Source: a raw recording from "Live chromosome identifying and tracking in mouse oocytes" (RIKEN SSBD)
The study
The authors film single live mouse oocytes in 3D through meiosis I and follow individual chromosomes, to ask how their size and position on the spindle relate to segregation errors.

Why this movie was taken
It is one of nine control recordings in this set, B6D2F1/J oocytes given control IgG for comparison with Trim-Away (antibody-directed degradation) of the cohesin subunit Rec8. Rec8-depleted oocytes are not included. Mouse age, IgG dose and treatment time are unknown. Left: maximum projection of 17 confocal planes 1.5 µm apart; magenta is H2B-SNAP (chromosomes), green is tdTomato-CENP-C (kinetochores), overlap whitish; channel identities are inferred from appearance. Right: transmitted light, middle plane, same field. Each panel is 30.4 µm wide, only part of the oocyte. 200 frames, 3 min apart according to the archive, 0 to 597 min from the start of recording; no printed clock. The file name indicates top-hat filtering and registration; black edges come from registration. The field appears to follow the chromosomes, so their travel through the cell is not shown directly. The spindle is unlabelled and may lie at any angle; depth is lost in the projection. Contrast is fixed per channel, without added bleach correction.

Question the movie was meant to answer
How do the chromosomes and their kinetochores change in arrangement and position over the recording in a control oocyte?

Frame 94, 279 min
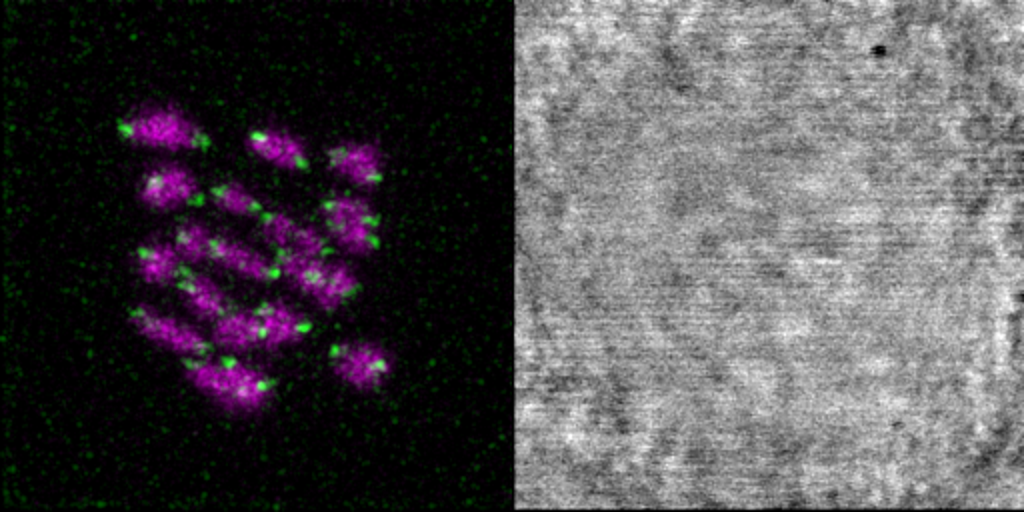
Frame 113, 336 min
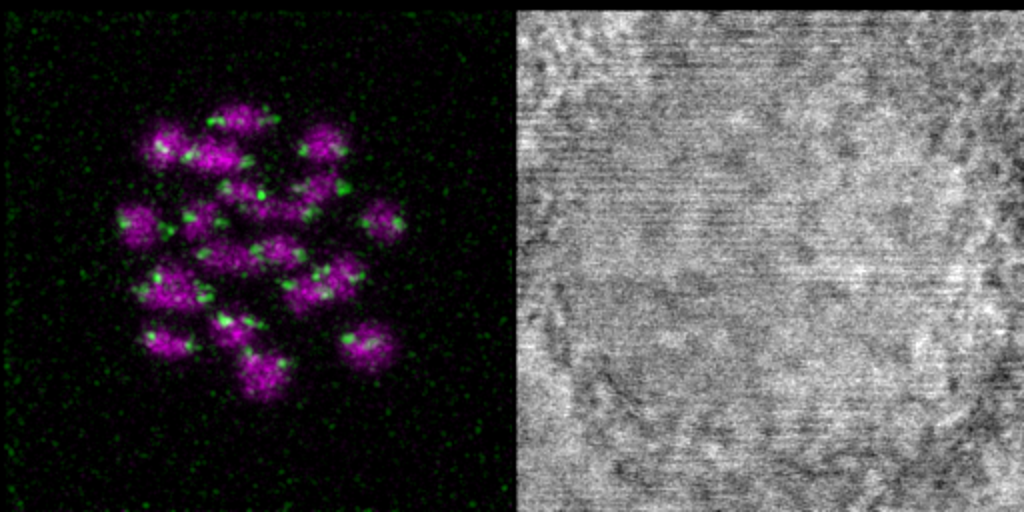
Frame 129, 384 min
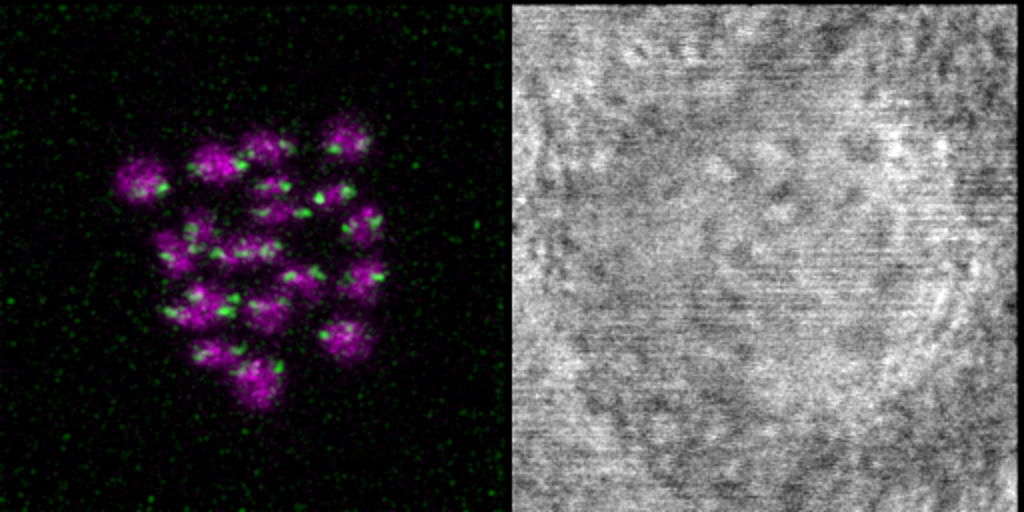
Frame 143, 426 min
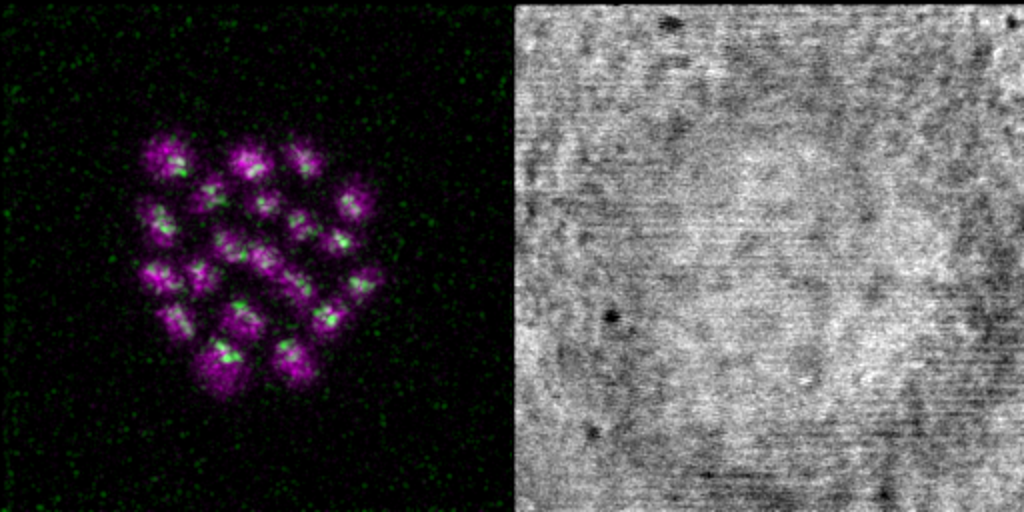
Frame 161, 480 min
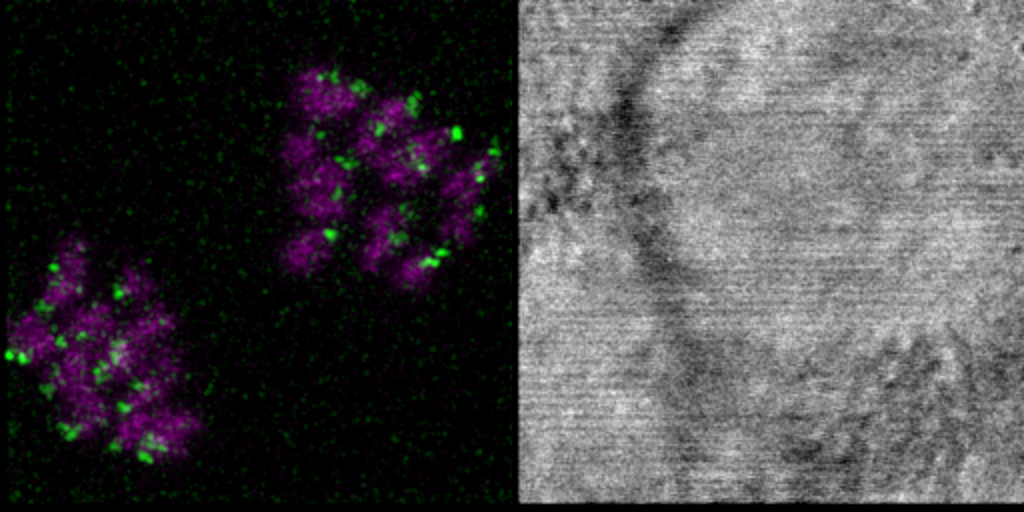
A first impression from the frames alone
An organelle-poor zone becomes visible around the bivalents and may outline the unseen spindle. From about 306 min a smooth, later brighter zone bordered by granular cytoplasm becomes clear within the field. It looks broad at 336-357 min, when foci axes lie in the view plane, and rounder and smaller at 426-441 min, when foci pairs end close together. Spindles in mouse oocytes exclude or gather organelles around them (established knowledge). The changing outline could therefore independently support the reading that the spindle turned end-on at 426 min, and the tightening could report spindle compaction (inference). A change in focal plane is an alternative.

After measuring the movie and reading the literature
A clear zone outlines the unlabelled egg spindle
In ordinary transmitted light, a smooth, granule-poor area surrounds the chromosomes in three of four filmed mouse eggs, narrows over several hours, and is longest along the line joining the kinetochores when that line lies in view, so it probably marks the territory of the unlabelled spindle.

What could not be tested comes first: these movies carry no microtubule or organelle label, no record of focus and no usable depth. That the clear zone is the spindle, and how far the spindle tilted, are therefore inferences.

A mouse oocyte builds its first meiotic spindle slowly in cytoplasm crowded with organelles. In this control movie transmitted light shows a smooth territory around the chromosomes with a granular border. Texture inside is about 60% of that outside. The observation is confirmed, with a correction: the zone does not emerge at 306 min. It is present hours earlier near the field limit and shrinks from about 14.5 um radius at 177-237 min to 8.5 um at 447 min. It brightens in this oocyte, but not in the two others.

The zone occurs in 3 of 4 oocytes; the fourth lacks contrast. In both other measurable oocytes it is longer along the projected kinetochore axis once that axis lies in view: L1 in 37 of 39 time points from 249 min, L2 in 49 of 51 from 177 min. Before 249 min L1 does not show this (4 of 12). In the main oocyte, at 453-477 min, the zone stretches and its fitted axis matches the kinetochore axis within 30 degrees in 5 of 5 fits (4 of 5 wedge measurements agree). This supports spindle territory, including any organelle-poor surroundings.

The proposed rotation is less secure. The zone was near-round at 249-447 min, and two methods disagree about its slight long axis, so shape gives no independent support for a turn at 426 min. The chromosomes formed a near-round disc from about 300 min, suggesting the spindle was already steeply inclined. Pair length does fall from 2.45 to 1.70 um, so some turning is likely, and it correlates with zone radius (rho 0.65). Yet the width across the axis, which turning alone should not change, falls at 1.41 um/h, close to 1.34 in L1 and 1.22 in L2; L1 narrows with its axis in plane and its visible length unchanged. Narrowing therefore probably dominates. Focus drift remains possible: outer texture is steady in the main movie but falls in L2. An organelle rim closing in cannot be separated from a thinning spindle.

The transmitted image is a single plane, not a projection; kinetochore axes do come from a projection.

The nearest known result is PMC6959240: mitochondria gather around the mouse MI spindle after nuclear breakdown. PMC12457643 reports the sphere-to-elongated spindle change, and PMC11423871 label-free MII boundaries. The source paper was not found. What remains is modest: a rough label-free width and axis readout in three oocytes, awaiting tubulin.

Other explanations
1. Turning end-on explains the tightening (first reader; about 20% as main cause; some contribution likely). For: circular radius and pair length correlate over 177-447 min (rho 0.65), the length along the pair axis also shrinks (-1.04 um/h), and the pairs are shortest at 399-447 min. Against: during 213-327 min radius falls 13.6 to 11.4 um (16%) while pair length falls only about 0.12 um/h (about 9% in total; a real fall, rho -0.73); the width across the axis, which turning should not change, falls most; along/across ratio does not follow pair length (rho -0.01); L1 narrows with its axis in plane.
2. Focal-plane drift (about 10-15%). For: one transmitted plane, no z record; in L2 the outer texture itself falls (rho -0.74), so its focus or contrast was not steady. Against in the main movie: outer texture is steady (rho -0.13) and chromosomes remain refractile in plane.
3. Former nucleoplasm rather than spindle: plausible before about 200 min, when the zone fills the old nuclear area; less so later, given the axis alignment.
4. Organelle rim closing in without spindle narrowing: compatible with all data and not separable without labels.
5. Processing. The transmitted image is one plane, not a projection; 3-5 frame averaging and smoothing blur the edge but the zone is visible in single frames. Pair axes and the chromosome disc DO come from a maximum projection, so tilt is only indirect. The field limit caps long dimensions. Top-hat filtering or registration producing the border: <3%.

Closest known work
Nearest, PMC6959240 (opened): mouse oocyte MI; after GVBD mitochondria gradually accumulate around the assembling spindle over 2-3 h, outside a layer of ER-like vesicles; its Fig. 3b caption lists time-lapse DIC with mitochondria and may show the same zone (figure not seen). Same: organelle rim around the spindle. Differs: labelled organelles; no outline against kinetochore axes in the passages read.
PMC12457643 (opened): mouse MI; 3D EGFP-MAP4 spindle starts spherical and its aspect ratio rises gradually. Same: shape change. Differs: fluorescent microtubules.
PMC7253481 (opened): mouse MI spindle aspect ratio from EGFP-Map4; slow bipolarization.
PMC11423871 (opened): label-free polarised-light boundary of mouse MII spindles; different stage and method.
PMC11095938 (not opened; abstract): ER and mitochondria around the spindle.
Left as new: only the narrowing rate of the zone in plain transmitted light, in 3 oocytes.

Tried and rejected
A radial profile without chromosome masking gave the same trend but a noisy centre. Ellipse fits are field-limited before about 270 min and poor at 399-447 min (R2 about 0.4-0.5). Unmasked wedge crossings were caught by chromosomes at 405-441 min and were replaced by masked wedge fits. Withdrawn after a check: that the slight long axis at 249-396 min lies across the kinetochore axis (the two methods disagree), and that pair length was flat or rising during all of the early contraction (it fell about 9% over 213-327 min). Against the reading: 1 of 5 wedge time points at 453-477 min, 8 of 12 L1 time points at 177-246 min, falling length along the axis in L2 (-0.49 um/h), and no brightness rise in L1 or L2. Pair axes are automatic 2D pairings, not 3D tracks. L10 could not be measured. Time points within a movie are not independent, so their p values are descriptive.

